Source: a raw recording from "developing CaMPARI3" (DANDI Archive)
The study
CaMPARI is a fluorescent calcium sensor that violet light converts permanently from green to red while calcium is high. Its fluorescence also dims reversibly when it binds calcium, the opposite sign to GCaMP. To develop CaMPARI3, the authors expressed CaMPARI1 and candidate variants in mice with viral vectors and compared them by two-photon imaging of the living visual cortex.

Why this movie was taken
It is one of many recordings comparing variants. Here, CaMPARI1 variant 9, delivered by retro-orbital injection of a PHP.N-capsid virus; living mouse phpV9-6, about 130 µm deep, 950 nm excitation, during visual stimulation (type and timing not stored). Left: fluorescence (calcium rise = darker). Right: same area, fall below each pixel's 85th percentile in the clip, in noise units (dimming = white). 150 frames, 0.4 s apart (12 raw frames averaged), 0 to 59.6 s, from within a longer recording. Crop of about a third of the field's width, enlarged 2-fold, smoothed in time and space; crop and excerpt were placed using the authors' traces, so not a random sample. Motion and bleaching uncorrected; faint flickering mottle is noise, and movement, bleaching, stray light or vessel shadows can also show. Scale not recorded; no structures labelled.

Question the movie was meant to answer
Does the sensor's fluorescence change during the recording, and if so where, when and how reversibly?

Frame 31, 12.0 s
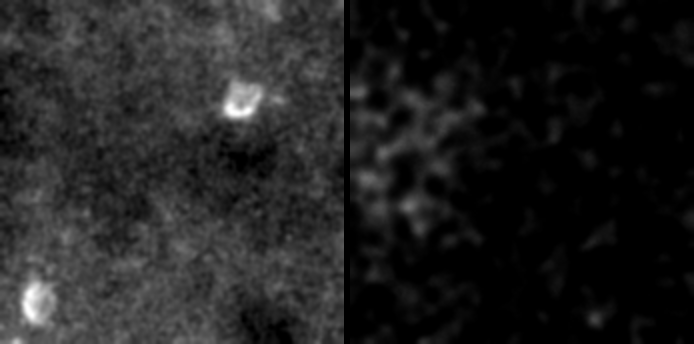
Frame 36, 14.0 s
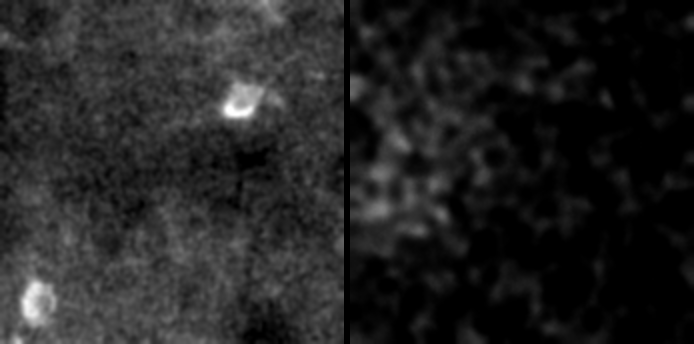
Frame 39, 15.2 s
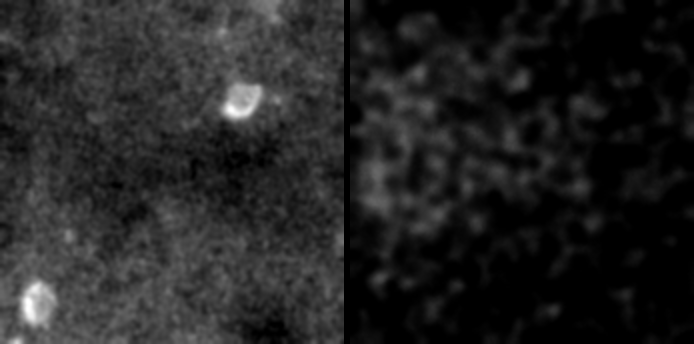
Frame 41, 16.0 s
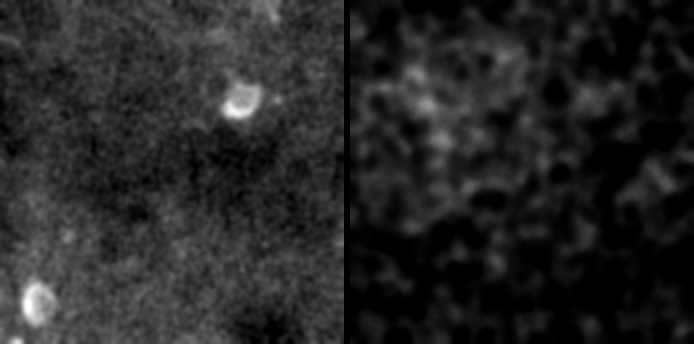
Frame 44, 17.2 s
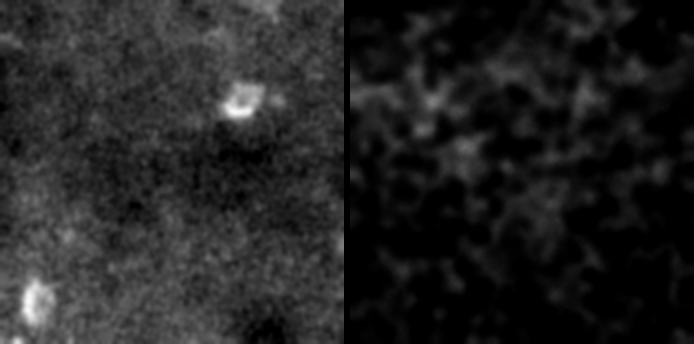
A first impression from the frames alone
A broad patch of reversible dimming travels slowly across the neuropil while the lower tissue stays steady. Seen: neuropil above the lower neuron dims from about 9 s. The loss then moves past the upper neuron (about 18-21 s), reaches the tissue beyond it (about 20-23 s) and clears by about 25 s. Each place recovers, so bleaching is not the main cause. Inference: if the soma is about a dozen micrometres wide (no scale was recorded), the patch moves at roughly ten micrometres per second. That is far slower than ordinary travelling cortical activity. A small, fully reversible loss that spares the lower field also does not look like spreading depolarization. Candidates are a change in a vessel above the plane, an object in or above the tissue, local axial deformation, or a slow calcium wave in neuropil. Whichever it is, it gives a false activity-like dip in a sensor that reports calcium by dimming, so it matters for ranking variants.

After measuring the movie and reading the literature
Slow dimming wave crosses mouse visual cortex
In one recording from a living mouse's visual cortex, a patch of the calcium sensor's glow several cell-widths across dimmed, drifted across the tissue at about one cell-width per second and recovered; a slow calcium wave is the likeliest cause, but a passing shadow is not excluded.

One travelling dimming event is present in 1 of 6 movies examined. A patch of neuropil dims from about 8-9 s at the left, is deepest there at 14.4 s, reaches the upper neuron at about 20-21 s and leaves at the upper right by about 25 s. Neuropil loses 4-6% of raw fluorescence and the upper soma 10%; lower tissue and the lower neuron lose nothing measurable. Mean speed is 17-20 raw px/s, dwell 5.6 s. With an inferred pixel size this is about 10-15 um/s (a check for the set-up).

The advance is uneven: minima fall into a left group at 14.4-16.4 s and a right group at 19.2-20.4 s, while onsets are more continuous. It may be two adjoining regions dimming in turn.

Motion and bleaching are poor explanations. The wave score is -1.16% (-1.12% without the soma) against at most -0.63% in the five other movies and -0.55% for brightening here; it recovers the event when injected.

Could processing have made it? Averaging 12 frames and Gaussian smoothing blur, but cannot create an event lasting 15 s over 170 px. The baseline display is not the evidence; left-panel intensity is. Crop and excerpt were chosen for the clearest dip, so the event is selected, its frequency is unknown, and origin and end lie outside view.

Cause is untested. The needed channel, dark level, full field and vessel label are absent. I favour calcium (about 55%): right sign, microwave-like speed, off-vessel path, and a patch narrower than a surface shadow should be (inference). Against it: the soma-to-ring ratio, 2.95 (2.16-3.8), is compatible with a plain shadow if the detector offset is 122-207 and incompatible if it is near 90; photon statistics could not decide. Soma and ring dip together, soma centre and rim equally, and mid-path weakening is only 1-2 SD. Vessels dilating in turn above the plane remain possible; hemodynamic occlusion in V1 is documented. Shadow stays at about 30%.

Nearest known: hippocampal microwaves after AAV indicator expression, at 5-25 um/s, with none seen in V1 or S1 of over 20 mice. If this is calcium, what is new is a smaller cortical case in one mouse. Whether virus or sensor caused it, or whether it recurs, is not shown. The first reader's description holds. Its statement that the dip falsely mimics activity is not established, because the dip may be activity. The source paper was not found.

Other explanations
1. Blood-related or other moving shadow, about 30%. For: two-photon hemodynamic occlusion of inert GFP in V1 is documented; near-simultaneous soma and ring; pure shadow implied offset 181 (CI 122-207). If the offset is 90 the expected ratio is 1.95 (excluded); at 150 and 167 it is 2.43 and 2.68 (allowed). The darkest tissue in another recording, 166, caps the offset only if it is shared. Against: patch size, off-vessel path, uneven timing, no visible moving structure or dilating vessel. Two vessels above the plane dilating in turn would fit the two groups of minima.
2. Ordinary stimulus- or state-driven population activity, including a retinotopic sweep, about 10%. For: recorded during visual stimulation. Against: stimulus not stored; the similar paper used 4 s drifting gratings repeated every 8-12 s, and nothing repeats in 60 s.
3. Local deformation or focus change, about 4%. Against: registration and near-absence of brightening pixels.
4. Spreading depolarization, about 1%. Against: small, brief, spares adjacent tissue, no after-effect.
An astrocyte calcium wave is within the calcium explanation: the promoter is unknown.
Bleaching, noise and display scaling are rejected: the loss is in the left panel, recovers and travels.

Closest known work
Nearest: PMC11265795 (passages opened), hippocampal Ca2+ microwaves after AAV-synapsin GCaMP/R-CaMP. Same: slow (5-25 um/s), confined, non-rhythmic, virally expressed indicator. Differs: CA1/CA3, local injection, brightening indicators, 200-300 um wide; none in V1 or S1, n > 20 mice. What is left as new: one cortical, smaller, CaMPARI event after systemic delivery, if it is calcium.
PMC12119086 (passages opened): hemodynamic occlusion in two-photon V1 imaging; same sign; no slow travelling patch in the passages read.
PMC9871923 (passages opened): CaMPARI1 and CaMPARI2 in V1, 950 nm, 512x512, 30 frames/s, 300 um field; no wave in the passages read.
PMC5550430 (not opened, search opening only): drug-induced V1 seizures as standing waves and their propagation.

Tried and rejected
- Offset from photon statistics over six movies: intercepts 82-262, inconsistent. Cannot settle shadow versus calcium.
- Pixel-wise regression of loss on brightness: implied offsets -10 to 206 by region, unusable.
- A first profile suggested the soma centre dims more than its rim; after re-centring they are equal (z 0.0), claim dropped.
- Soma-to-ring lag includes zero.
- "Fades and re-grows" in mid-path: after tile averaging with noise the weakening is 1-2 SD, claim narrowed.
- The shuffled null of the wave score destroys spatial correlation and was too easy; replaced by sign-flipped scores and other movies, and repeated with the soma masked.
- Positive control for cell dips: 3 soma events in 2 other movies show large somatic loss and little or no ring loss.

